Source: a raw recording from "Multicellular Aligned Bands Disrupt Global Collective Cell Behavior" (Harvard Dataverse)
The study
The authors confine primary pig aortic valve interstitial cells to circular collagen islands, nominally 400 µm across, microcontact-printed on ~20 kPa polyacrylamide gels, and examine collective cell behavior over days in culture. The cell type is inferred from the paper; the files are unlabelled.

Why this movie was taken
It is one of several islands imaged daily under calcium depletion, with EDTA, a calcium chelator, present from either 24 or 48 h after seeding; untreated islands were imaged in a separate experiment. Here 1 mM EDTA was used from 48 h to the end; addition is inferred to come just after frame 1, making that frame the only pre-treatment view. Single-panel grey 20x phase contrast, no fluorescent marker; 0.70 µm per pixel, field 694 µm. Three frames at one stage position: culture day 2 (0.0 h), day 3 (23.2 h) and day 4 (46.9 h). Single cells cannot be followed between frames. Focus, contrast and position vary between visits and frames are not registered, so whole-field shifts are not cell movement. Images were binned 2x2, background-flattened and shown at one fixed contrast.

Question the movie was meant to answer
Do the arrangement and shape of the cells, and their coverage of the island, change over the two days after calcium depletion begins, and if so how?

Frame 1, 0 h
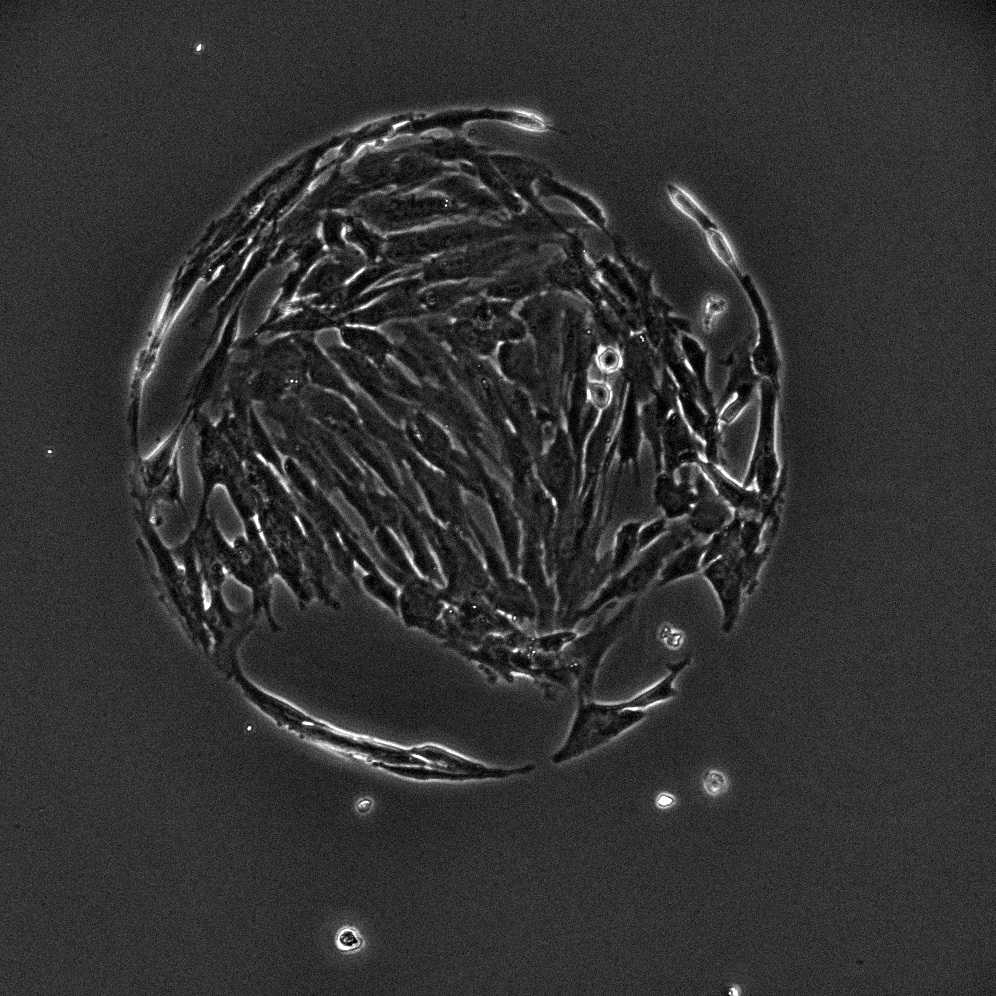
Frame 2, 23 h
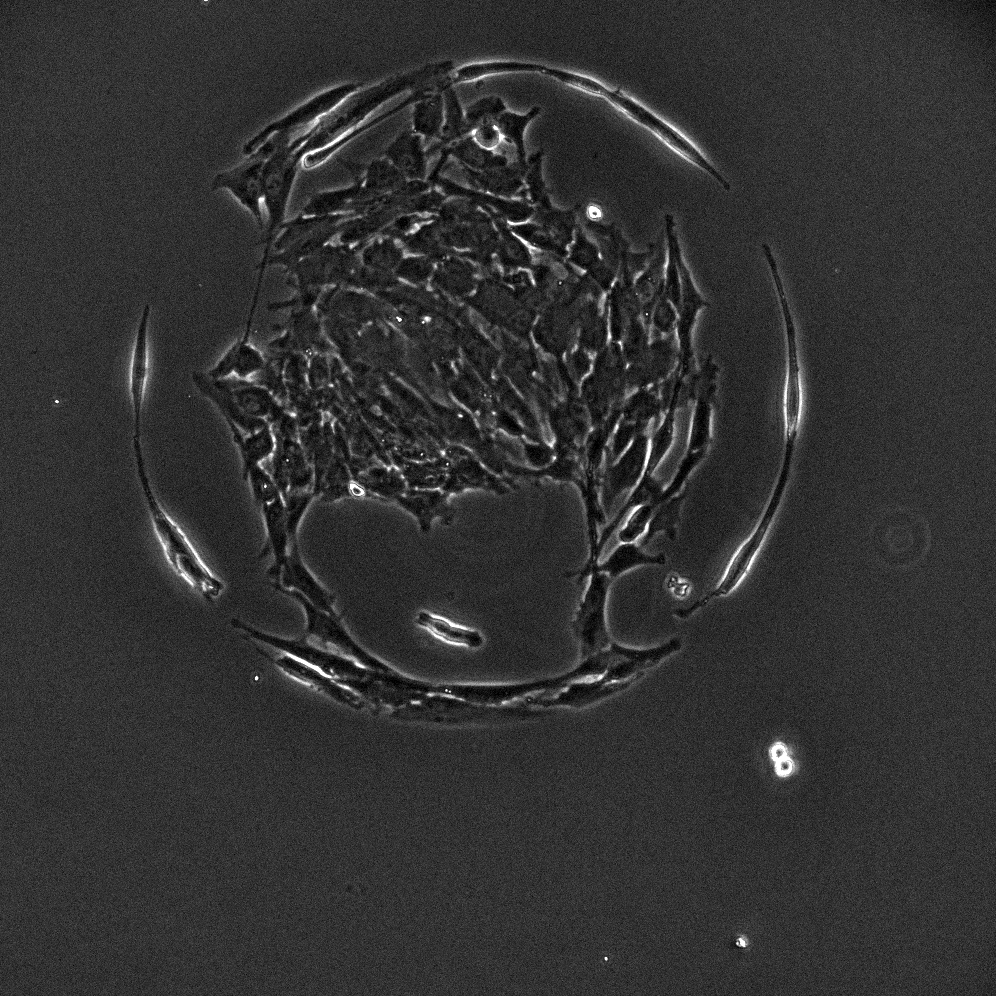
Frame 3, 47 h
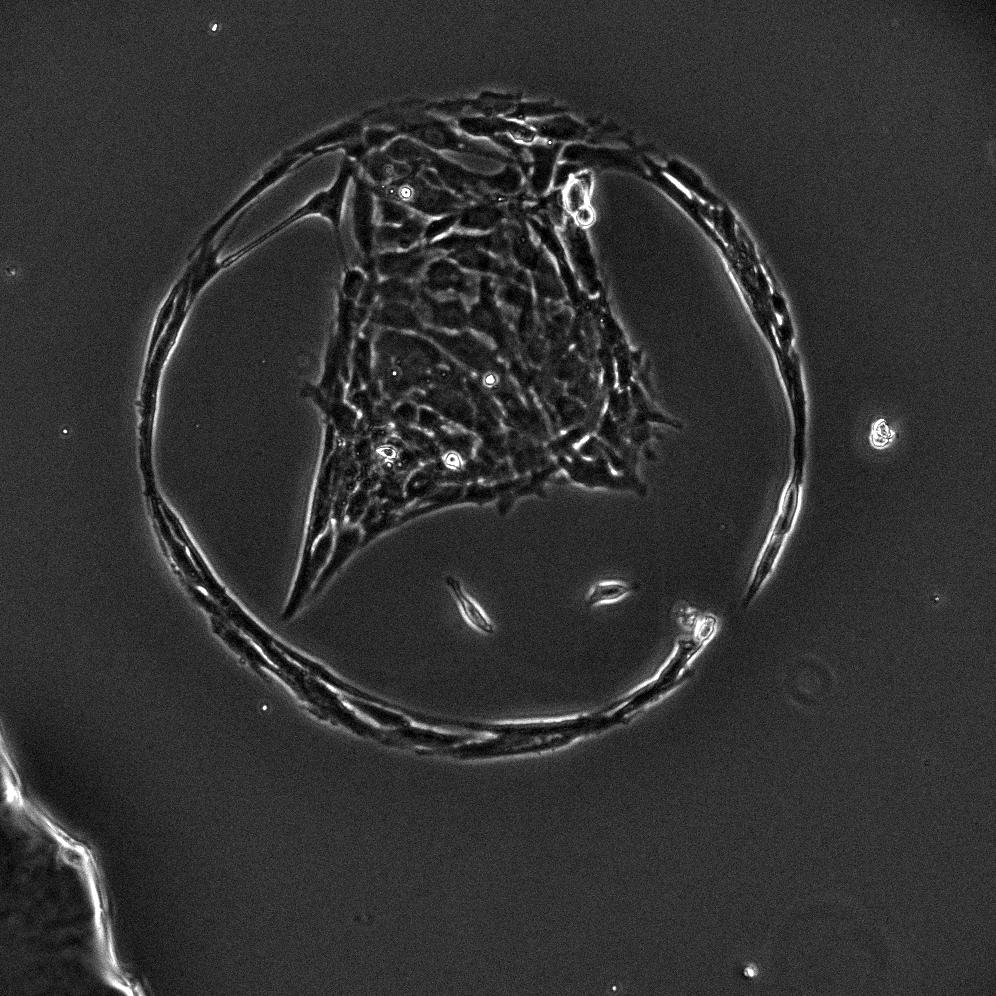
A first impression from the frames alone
Slender rim arcs become a nearly closed multicellular bundle while the sheet retreats. At 23 h the left and right borders carry isolated arcs, each apparently only one or two cells wide and long, with short gaps between tapered tips. By 47 h a thicker band of aligned cells runs round most of the border, although the sheet has lost area. Rim adhesion and rim cell-cell joining therefore persist, or re-form, under nominal calcium depletion. Border guidance, proliferation, or recruitment from the lost pillars could each supply the cells. Daily frames cannot separate these.

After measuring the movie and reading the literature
Thin cell rim refills as the sheet shrinks
On one round patch of valve cells nominally given a calcium-removing chemical, the ring of cells along the border thinned and broke on the first day, then became wider and nearly complete on the second day while the central sheet kept shrinking.

Valve interstitial cells on a round collagen island form a sheet anchored to the edge of the print. Here the sheet pulls inward over two days of nominal EDTA treatment and leaves a rim of cells behind. What caused the rim to change was not tested: nuclei, tracks, junction stains, calcium readings and untreated islands were not available.

The first reader's description holds for this one island. The border fits a circle of the same radius in all three frames. From 23 to 47 h the empty border falls from 12.6% to 0.1%, or 21.5% to 2.5% at a stricter threshold. Of 10 fixed rim sectors free of the sheet, 7 widen and 1 narrows, at each of three thresholds. Left and right arcs widen under every setting; the upper-right median does not, and the bottom, already multicellular, gains no area. A gap of about 5 degrees remains and the lower right is still single file.

The first account leaves out the starting state. At 0 h about 90% of the border was occupied, and several sectors were wider than at 47 h, although contact with the sheet inflates those values. The rim thinned and was refilled.

Of five other islands opened, one (ROI5) refills most free sectors but leaves its lower right open. Two could not be tested. Two treated from 24 h do the opposite: the border opens and cells separate.

Cells following the edge and joining the rim is the likely account (inference, about 60%); division could supply most of them. Recruitment from the lost pillars has weak support, since a spike of the sheet ends free near the old left pillar at 47 h. The claim that rim cell-cell joining persists under calcium depletion goes too far: contact is seen, junctions are not. All four 48 h islands stay cohesive and both 24 h islands do not, so calcium may not have been effectively lowered, or older contacts may resist; dish, density, size and exposure also differ.

The nearest paper opened, PMC8478414, already reports edge-parallel fibroblasts on circular patterns, including after EGTA. Only the thinning and refilling of a detached rim is left as new. The source concerns aligned bands and includes calcium depletion, but could not be opened. This is a real, modest case of a known kind. Labelled nuclei with frequent frames would settle where the cells come from.

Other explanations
Source of the added rim width:
1. Division of rim cells as main source, about 25%: left-arc area rises 2.2-fold (3790 to 8476 um2), which about one division per cell plus growth could give. Untested.
2. Spreading, focus or halo only, about 5%: against it, filled gaps, more strips abreast, similar noise (11.8 and 11.8), and left and right gains at every setting. Halo widens thin rims, most in frame 2, so it works against the finding.
3. Other, including cells settling from the medium, about 10%: loose cells and debris are seen beside and inside the rim.
Separate question, why cells stay together in nominal EDTA:
4. Calcium not effectively lowered in this dish, about 40%: 4 of 4 viewed 48 h islands stay cohesive, 2 of 2 24 h islands separate. Start time, exposure length, density, island size and dish also differ.
5. Older contacts resist, or adhesion does not need normal calcium, about 25% together. The rest undecided.

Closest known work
PMC8478414 (opened, passages read), eLife 2021, is the nearest paper opened. Fibroblasts on 344 um circular patterns: 3T3 boundary cells stay aligned along the edge at 24 and 48 h, said to agree with earlier reports; REF 2c cells given EGTA at 24 h have edge-aligned boundary cells at 48 h; EGTA left single-cell traction unchanged; its introduction cites active dewetting of a monolayer. Same: circular confinement, edge-parallel cells, calcium chelator. Different: rat and mouse lines, rigid substrates for most tests, no rim left by a retreating sheet. Left as new: only the thinning and refilling of a detached rim, in 1 island and in part in a second.
PMC10334361 (source): could not be opened.
PMC10778193 (abstract only): porcine valve cell spheroids; a different question.

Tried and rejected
Dark-only rim width: rejected because bright halos of thin cells make false gaps (0-9 deg in frame 2, 8-17 deg in frame 3). Replaced by an absolute-deviation mask at three thresholds. The named arcs were chosen after seeing the frames, so twelve fixed sectors, three gap-bridging settings and shifted circle centres were then tried. The mask detects visible gaps (half of the 180-210 deg sector empty in frame 2) but misses the 5 deg gap in frame 3 at threshold 12. Measurements against the reading: 1 free sector narrower; upper-right median flat or lower at some settings; bottom flat; several sectors narrower than at 0 h; ROI5 lower right open; both 24 h islands opposite. ROI14 is not circular and was only viewed. First unrolled plot unreadable, redrawn. Nuclei were not counted: not resolved in the bundle. Two searches were refused at the limit.
Processing: binning, background division and fixed contrast could alter halos but not make a 23 deg gap fill; each frame is a raw single view, with no averaging or projection. Daily sampling hides the route and could miss shorter gaps or returns.

